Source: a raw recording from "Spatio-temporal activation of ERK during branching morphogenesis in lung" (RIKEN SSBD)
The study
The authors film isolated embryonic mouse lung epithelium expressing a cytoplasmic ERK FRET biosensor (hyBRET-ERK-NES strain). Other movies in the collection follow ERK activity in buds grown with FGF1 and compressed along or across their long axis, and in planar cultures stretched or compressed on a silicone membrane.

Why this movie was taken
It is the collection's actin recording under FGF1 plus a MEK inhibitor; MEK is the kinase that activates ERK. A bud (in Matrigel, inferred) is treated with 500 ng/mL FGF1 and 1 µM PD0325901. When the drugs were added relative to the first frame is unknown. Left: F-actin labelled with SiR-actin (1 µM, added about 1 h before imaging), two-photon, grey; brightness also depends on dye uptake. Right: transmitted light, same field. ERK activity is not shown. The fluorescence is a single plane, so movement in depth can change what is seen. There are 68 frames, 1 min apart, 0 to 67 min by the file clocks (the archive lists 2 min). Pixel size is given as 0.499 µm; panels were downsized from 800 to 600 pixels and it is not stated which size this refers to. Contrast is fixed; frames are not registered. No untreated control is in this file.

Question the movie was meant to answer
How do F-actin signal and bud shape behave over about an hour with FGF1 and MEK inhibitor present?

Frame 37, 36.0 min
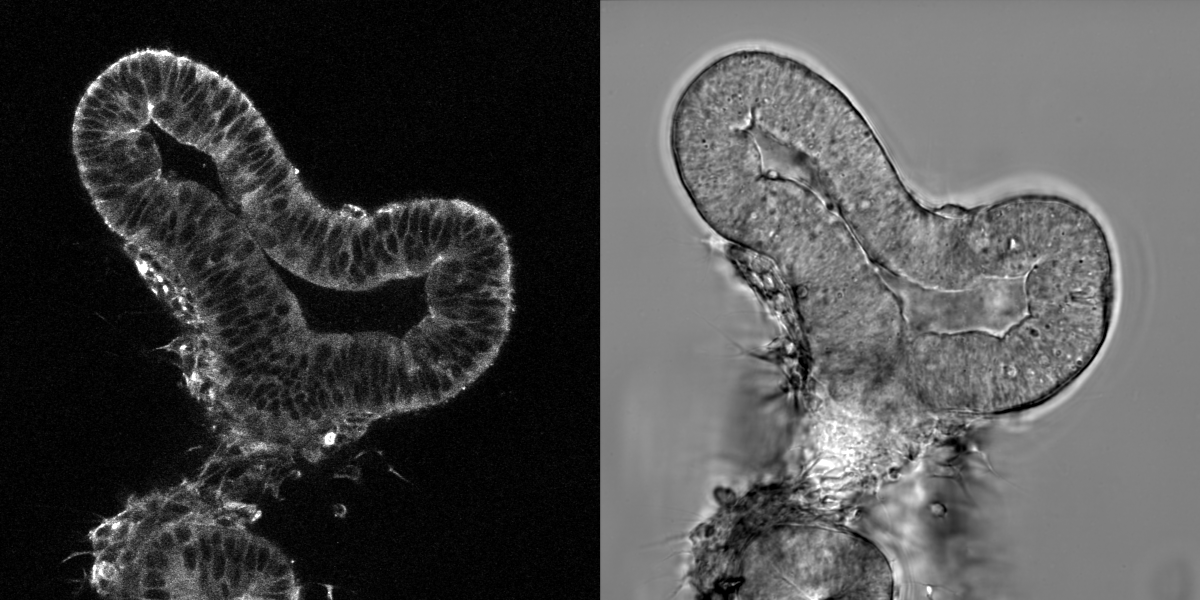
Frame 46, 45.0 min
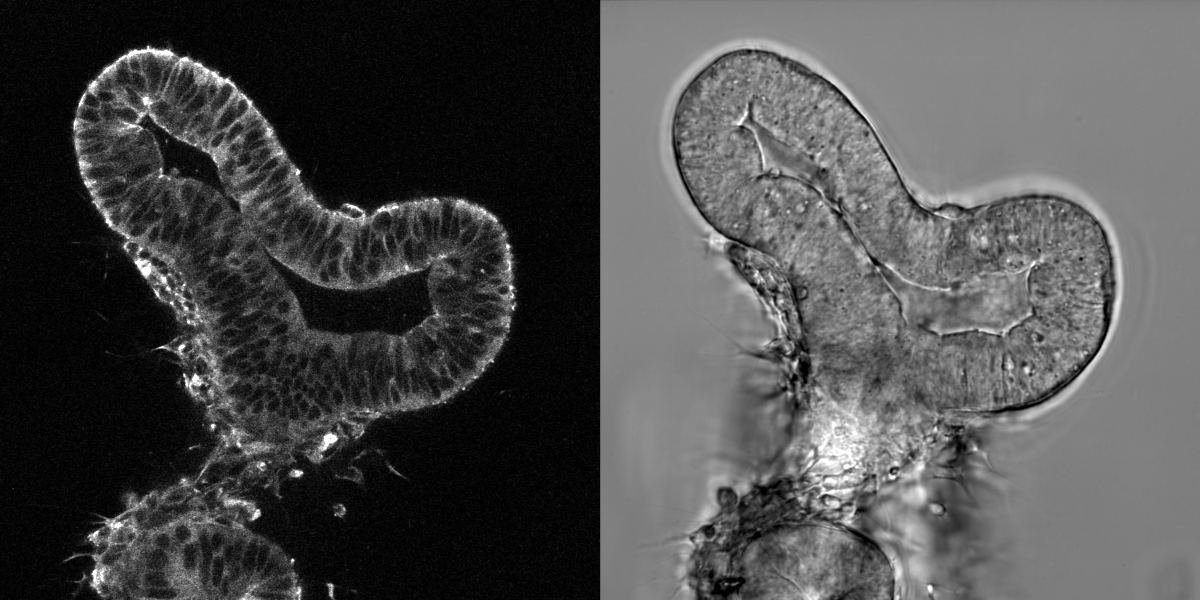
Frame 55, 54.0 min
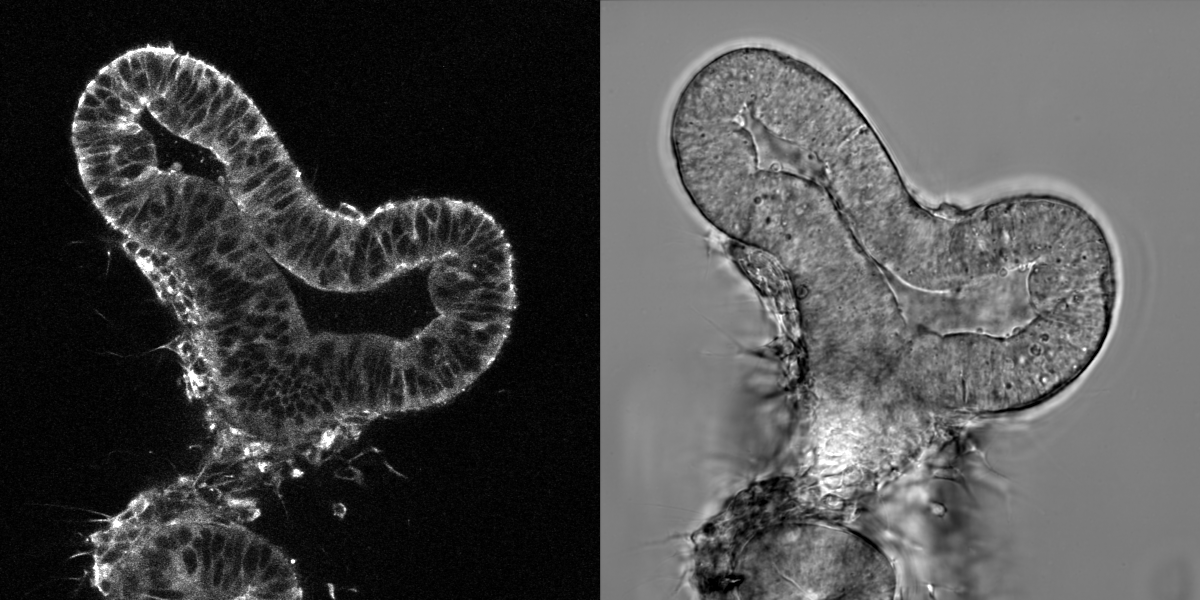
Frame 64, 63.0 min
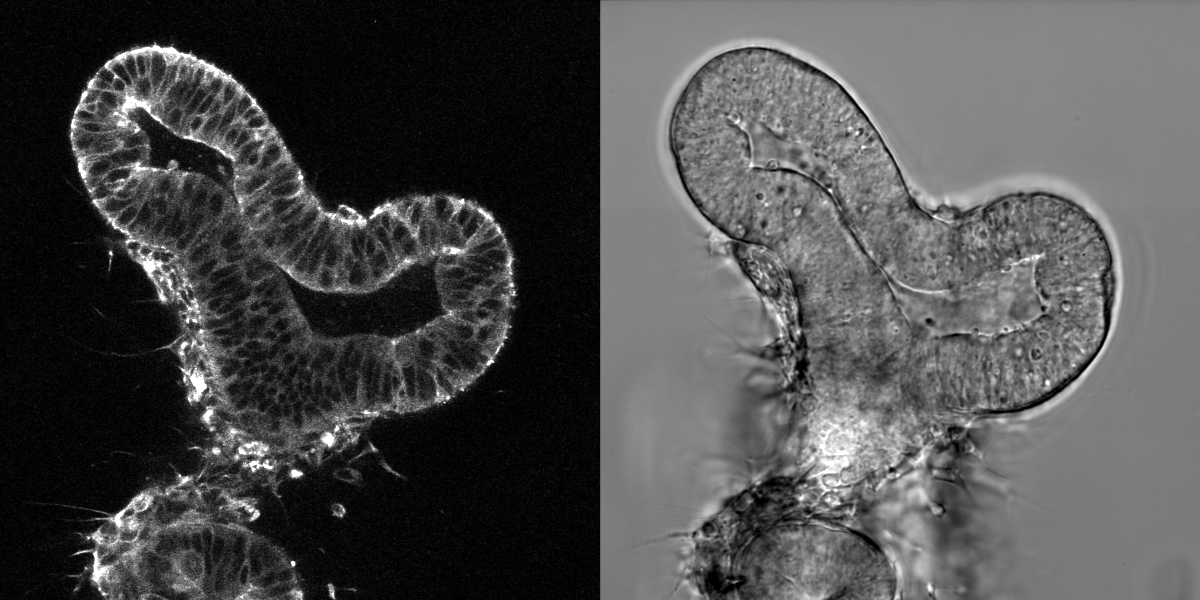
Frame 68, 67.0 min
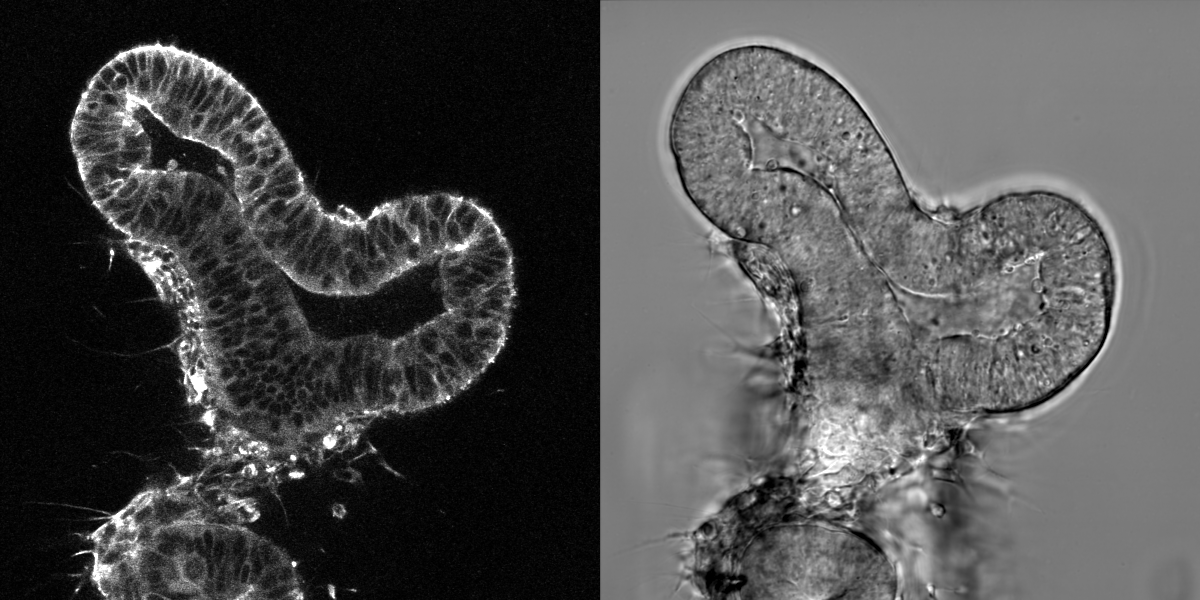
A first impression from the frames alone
Two apical surfaces facing the same lumen diverge in actin. Frames: the apical edge beneath the cleft becomes a continuous bright line, while the wall directly across the same lumen stays almost unlined. Late bright segments on the lower wall appear mainly toward the tip. Inference: the split may follow position along the tip-stalk axis, curvature (the lined wall bulges into the lumen), or basal contact with mesenchyme. Alternatively, the covered side gets less dye, or its edge is cut obliquely. Lumen chemistry alone cannot explain it because the fluid is shared.

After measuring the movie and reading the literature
Facing lung-bud walls diverge in actin signal
In one of the two fluid spaces of one mouse lung bud, the inner lining beneath the cleft and on the tip half of the lower wall gains actin label over an hour while the facing stalk-side wall does not, but the cause is untested and the second space shows gain on both sides.

The deciding tests, a z-stack, a membrane dye and a bud without mesenchyme or without inhibitor, do not exist in this dataset. The substitute I could run went against a general rule: mesenchymal cover does not predict which walls stay unlined. Of 24 arc segments, 12 of 14 free and 7 of 10 covered ones brightened by more than 15%; in the far lumen 5 of 5 covered segments did. What follows therefore concerns one lumen of one bud.

There the observation is real. The wall beneath the cleft rose from 93 to 127 grey levels at its apical edge, and its ratio to the cytoplasm just below from 1.22 to 1.85. Across the fluid, the stalk half of the lower wall fell from 81 to 65 and the stalk-side wall from 92 to 81. The tip half of the same lower wall more than doubled. Single frames and three band choices give the same directions, so averaging did not make it. In ratio the split is weaker: the lower stalk half also rises slightly (1.06-1.20x), and two earlier ratio measures showed little or no divergence.

In the other arm the outer wall gains more (82 to 156) than the inner (64 to 106), but both gain. So "one side gains, the other does not" stands at 1 of 2 lumens. The uncovered tip end does not gain in ratio either, which also speaks against "free walls gain". Curvature is weak for line brightness (-0.25 to +0.11) but reaches -0.45 for ratio, so it is weakened, not excluded.

Whether this is actin biology is open. Under the cleft the deep wall stays flat while the line rises, which a local change in gain cannot produce. On the stalk side, line and wall dim together while the mesenchyme brightens from 50 to 89, as bleaching without dye resupply or loss of light would give. The single plane could also contribute: the duct turns out of plane at the stalk corner, and stalk walls keep only 0.24-0.35 texture match over the hour against 0.59 under the cleft. Similar edge widths and lengthwise nuclei argue that obliquity is not the whole answer.

MEK's role is untested. The source article was not in the open collection. The nearest opened paper, PMC6721614, finds more apical cortical actin in mammary cells on concave surfaces; what remains new is only the hour-scale divergence of two facing walls, seen once.

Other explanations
1. Dye access or bleaching without resupply (about 35%, part of the 60%). For: whole covered wall dims while mesenchyme brightens. Against: slow uptake alone predicts a slower rise, not a fall; covered far-lumen segments rise 5 of 5.

2. Oblique cut or slow plane change (about 25%, part of the 60%). For: the stalk-side lumen line in transmitted light runs on below the fluorescent lumen; first-to-late texture match is 0.24-0.35 in the stalk walls against 0.59 under the cleft. Against: 20-80% edge widths are close (late 2.9 px cleft and stalk wall, 3.4 px lower stalk half); nuclei in the lower stalk half are cut lengthwise.

3. Mesenchymal cover or stalk position as the rule. For: near lumen, distance to mesenchyme correlates with line brightness 0.30-0.66; the lower wall switches at about x=390, near the end of cover. Against: far lumen correlation 0.03-0.17, and line/subapical ratio against distance is -0.10 late in the near lumen and -0.40 to -0.03 in the far one; 7 of 10 covered segments rise; the uncovered tip end does not gain in ratio.

4. Wall curvature (about 5-10%). For: line/subapical against curvature -0.45 and -0.32 in the near lumen (frames 31-40 and late), -0.29 and -0.30 in the far lumen, so bulging walls do have somewhat higher ratios. Against: line brightness against curvature only -0.25 to -0.21 near and -0.12 to +0.11 far; the far outer wall lines strongly with the opposite mean curvature to the cleft wall. Weakened, not excluded.

5. Lumen chemistry alone: disfavoured, as both walls face one fluid (inference).

6. MEK inhibition as cause: untested; no control, drug time unknown.

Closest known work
Nearest opened: PMC6721614, passages read. Mammary cells on concave channels have 1.2-fold more cortical F-actin, with F-actin and phospho-myosin nearer the apical side. Same: apical actin differing with position or shape in an epithelium. Differs: imposed curvature, fixed stain, another tissue.

- PMC11364422, passages read: mesenchyme-free mouse lung epithelium, ERK activity follows curvature, apical constriction modelled. Same tissue; no live actin or facing walls in the passages seen. It cites Miura & Shiota 2000 (actin filaments in mesenchyme-free lung bud), not available, title only.
- PMC10281517, passages read: human lung tip organoids; tip cells columnar, stalk cells cuboidal; PD0325901 for 4-7 days makes cells squamous or cuboidal. Same inhibitor; days rather than an hour.
- PMC9469998 and PMC5360446, passages read: focal adhesion kinase, F-actin and phospho-myosin in mouse lung; no facing-wall comparison seen.
- PMC3931740 (Kim 2013, chick apical constriction), tried, not in the open collection; from its title a precedent for local apical change in an airway.
- PMC8883488, author's ERK review, passages read: nothing on this.

Left as new: only the time course of two walls of one lumen diverging in label within an hour, in 1 of 2 lumens.

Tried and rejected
- Mesenchymal cover as a general rule: tested by ray casting to a hand-drawn mesenchyme line and rejected as general (7 of 10 covered segments rise).
- Curvature as the main variable: weak for line brightness, moderate for ratio.
- Distance-band apical/wall ratio: misplaced tip sectors, dimming denominator; it shows no divergence.
- Narrow-band line/subapical ratio: band missed the peak; it shows little divergence.
- Averaging or peak-picking as the source: rejected for absolute line brightness; single frames and band means give the same directions.
- Uniform brightening, splice or repeat: rejected.
- General rise at free basal edges: small (cleft side 74 to 82, tip 72 to 77).

